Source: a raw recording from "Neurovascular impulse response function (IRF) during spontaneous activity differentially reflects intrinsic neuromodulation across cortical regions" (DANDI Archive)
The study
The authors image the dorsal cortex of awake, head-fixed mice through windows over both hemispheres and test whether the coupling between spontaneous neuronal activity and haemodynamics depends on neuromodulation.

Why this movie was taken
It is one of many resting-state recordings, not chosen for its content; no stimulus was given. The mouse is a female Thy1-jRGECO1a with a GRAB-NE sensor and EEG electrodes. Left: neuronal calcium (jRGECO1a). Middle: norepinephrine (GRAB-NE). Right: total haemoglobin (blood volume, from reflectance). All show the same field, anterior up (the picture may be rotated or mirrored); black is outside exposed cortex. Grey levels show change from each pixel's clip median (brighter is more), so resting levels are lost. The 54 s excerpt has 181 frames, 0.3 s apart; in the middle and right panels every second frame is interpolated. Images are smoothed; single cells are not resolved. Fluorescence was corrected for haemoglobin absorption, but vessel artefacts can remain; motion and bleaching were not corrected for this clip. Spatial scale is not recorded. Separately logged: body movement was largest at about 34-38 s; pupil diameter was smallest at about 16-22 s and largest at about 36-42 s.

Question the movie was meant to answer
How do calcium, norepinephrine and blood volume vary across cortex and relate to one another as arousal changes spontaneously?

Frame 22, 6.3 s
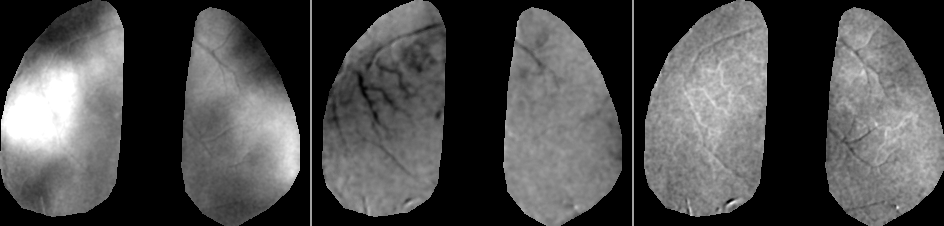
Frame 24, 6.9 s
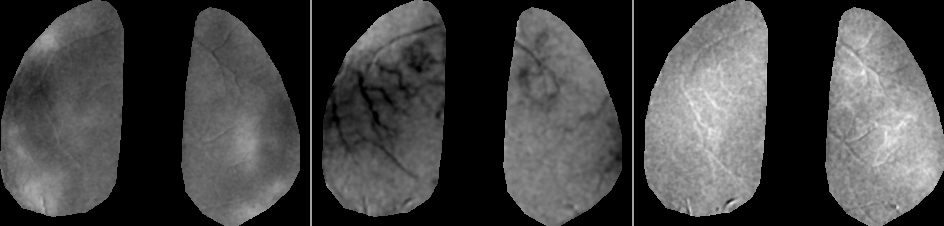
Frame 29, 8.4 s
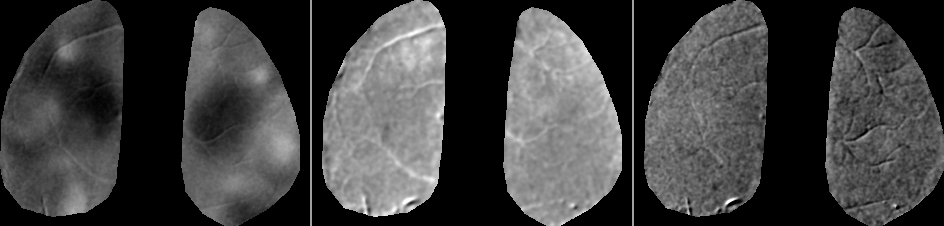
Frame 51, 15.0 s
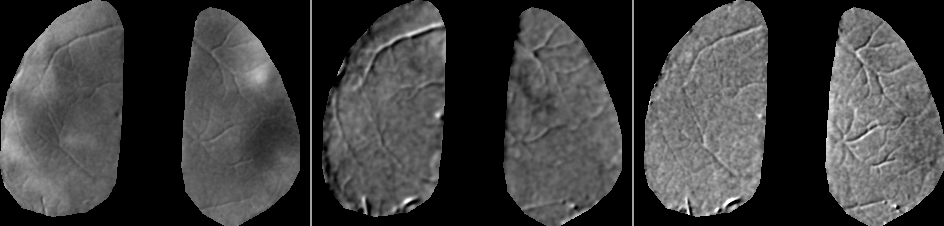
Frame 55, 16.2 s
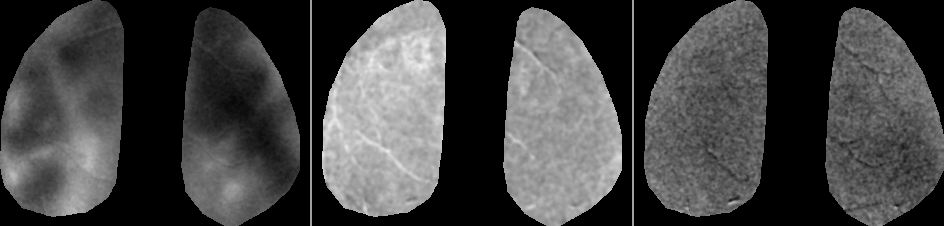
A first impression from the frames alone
Intense lateral calcium bursts leave little local blood response, unlike medial bursts. Seen: lateral bursts at 6.3, 15.3, 17.7 and 26.1 s are among the brightest calcium events, yet blood volume shows no clear matching lateral patch around 7.5, 16.2-16.8, 18.3 or 27.6 s. In the left-hand hemisphere the rise at 6.0-6.3 s is already under way before the biggest lateral burst, and blood volume is falling soon after. Central and medial bursts at 34.5-35.4 s instead produce strong filling in place. Inference: lateral bursts may be too brief, since many last one or two frames. Alternatively, their arterioles couple differently, or curvature at the window edge may weaken lateral reflectance sensitivity.

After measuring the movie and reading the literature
Sideways brain bursts draw weaker blood responses
In awake mice, brief bursts of nerve-cell activity at the sides of the cortex are followed by small local blood-volume increases, about half of what similar brief bursts nearer the midline get, and in a single film they are easily hidden by brain-wide blood changes.

The claim that came out against me first. I expected lateral and medial blood responses to become equal once bursts were matched for duration and integrated calcium. They did not. In five clips from two mice, 100 brief lateral bursts gave a mean local blood-volume excess of 0.146 uM, and 35 brief medial bursts 0.303 uM. Lateral was lower in 9 of 10 hemisphere-clips, and in 7 of 10 after scaling by each patch's share of the global blood signal (p 0.13). The first reader's regional contrast is therefore real in direction.

The stronger wording, that intense lateral bursts leave little or no matching patch, is too strong. The four named bursts are intense but last only 0.3-0.6 s and integrate to 1.4-2.9 %·s, whereas the central burst lasts 2.4 s and integrates to 17-19 %·s. After all four the lateral patch gains blood relative to the rest of its hemisphere (0.10-0.25 uM), though only 17.7 s is clearly beyond chance singly, and 6.3 s depends on how the patch is drawn. Across clips the excess is positive after 110 of 138 lateral bursts, against 48% at random times. After 15.3 and 26.1 s absolute blood volume falls, since the whole hemisphere is falling, so the eye sees no patch.

Other measurements warn against overconfidence in local lateral coupling. A regression on regional averages finds lateral calcium informative, beyond hemisphere blood volume, in only 2 of 10 hemisphere-clips, against 10 of 10 medially. The lateral-minus-medial test passes in 10 of 10, but medial activity could carry it.

The cause of the weaker lateral response is untested. On the left, the global blood signal also shrinks laterally in 5 of 5 clips, which suggests optical or vascular sensitivity; on the right it shrinks in only 1 of 5, yet the gap persists after scaling. Calcium kept at every third 10 Hz frame undersamples one-frame bursts and could overstate lateral integrals, so the excerpting may have produced part of the gap. Differences in indicator signal and true arteriolar coupling remain possible. The claim covers these two mice only.

The dataset's title and abstract make regional and neuromodulatory dependence of coupling the subject, but the paper could not be found. The nearest study opened, PMC10592480, reports blood rises after neural events in almost all regions and vascular smoothing of fast activity, while leaving regional response consistency open. What remains new is, at most, a weaker matched lateral response, at low confidence.

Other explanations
1. Brevity alone: for, the duration difference; against, the deficit survives matching (9 of 10 hemisphere-clips). About 10% as sole cause.
2. Optical sensitivity or window curvature (about 45% as a contributor): for, global loading is lower laterally on the left in 5 of 5 clips, and PMC11177117 describes medial-to-lateral intensity differences from curved glass; against, right-hand loading is lower in only 1 of 5, yet the right deficit persists after scaling.
3. Sampling or selection (about 40% as contributor): every-third-frame calcium may overstate the duration of single-frame lateral events, and true integrals at 10 Hz are unknown. Medial brief bursts may be fragments of longer or behaviour-linked activity (matched integrals also differ slightly).
4. Regionally weaker coupling, or more calcium signal per unit activity laterally (about 25%): for, residual deficit on both sides; against, small n, two mice, one unmatched hemisphere-clip (rec_16137881 left) and whisker-evoked hyperaemia exists in lateral barrel cortex, though its gain was not compared.
5. Movement or NE-linked global vascular change makes central filling large: body movement was at 34-38 s, but filling maps onto the calcium patch (r 0.80-0.86). Not separated.

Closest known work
PMC10592480 (opened in passages; nearest): awake Thy1-jRGECO1a mice, widefield calcium and HbT. Same: strong resting dynamics in lateral somatosensory cortex, HbT rises after neural events in almost all regions, smoothing that removes fast neural information. Differs: says it does not comprehensively evaluate HRF consistency across regions, so a weaker lateral gain at matched burst size is what would remain new.
PMC11177117 (opened in passages): awake jRGECO1a widefield system, whisker-evoked barrel hyperaemia, curvature-related medial-to-lateral intensity. Differs: no spontaneous lateral-medial gain comparison in the passages read.
PMC4922613 (opened in passages): local against larger global haemodynamic components, tracking pupil, in mouse visual cortex. Same masking principle; no simultaneous calcium.
PMC5206542: not in the open collection.

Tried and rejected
My earlier reading, that brevity and masking explain nearly all of it, was cut back: the matched-burst test came out against it.
Pixel-block burst averages were noisy and non-independent: left lateral raw -0.01 against medial +0.49 uM, and after hemisphere removal +0.05 against -0.06.
Raw correlation without global removal is misleading (negative in rec_16137782). Whole-field global regression gave lateral r up to or above medial on the right and in part of the left in the main clip, but regional partial regression did not; both are reported. Pixelwise partial r of 0.30-0.65 in three clips had no shift null; the regional version with a null is significant in only one of those three clips.
The single-burst prediction for 6.3 s failed numerically and is not used. Prediction with medial gain for 15.3 and 26.1 s: 0.35 and 0.22 uM (lateral HbT SD 0.28).
Untestable here: full 10 Hz calcium, resting reflectance for a sensitivity map, whisker-evoked responses.
Display saturation about 0.2% of calcium pixels. Excerpting, interpolation, median subtraction and smoothing can distort amplitudes and timing, though they act equally in both regions; undersampling does not, because brief events suffer most.

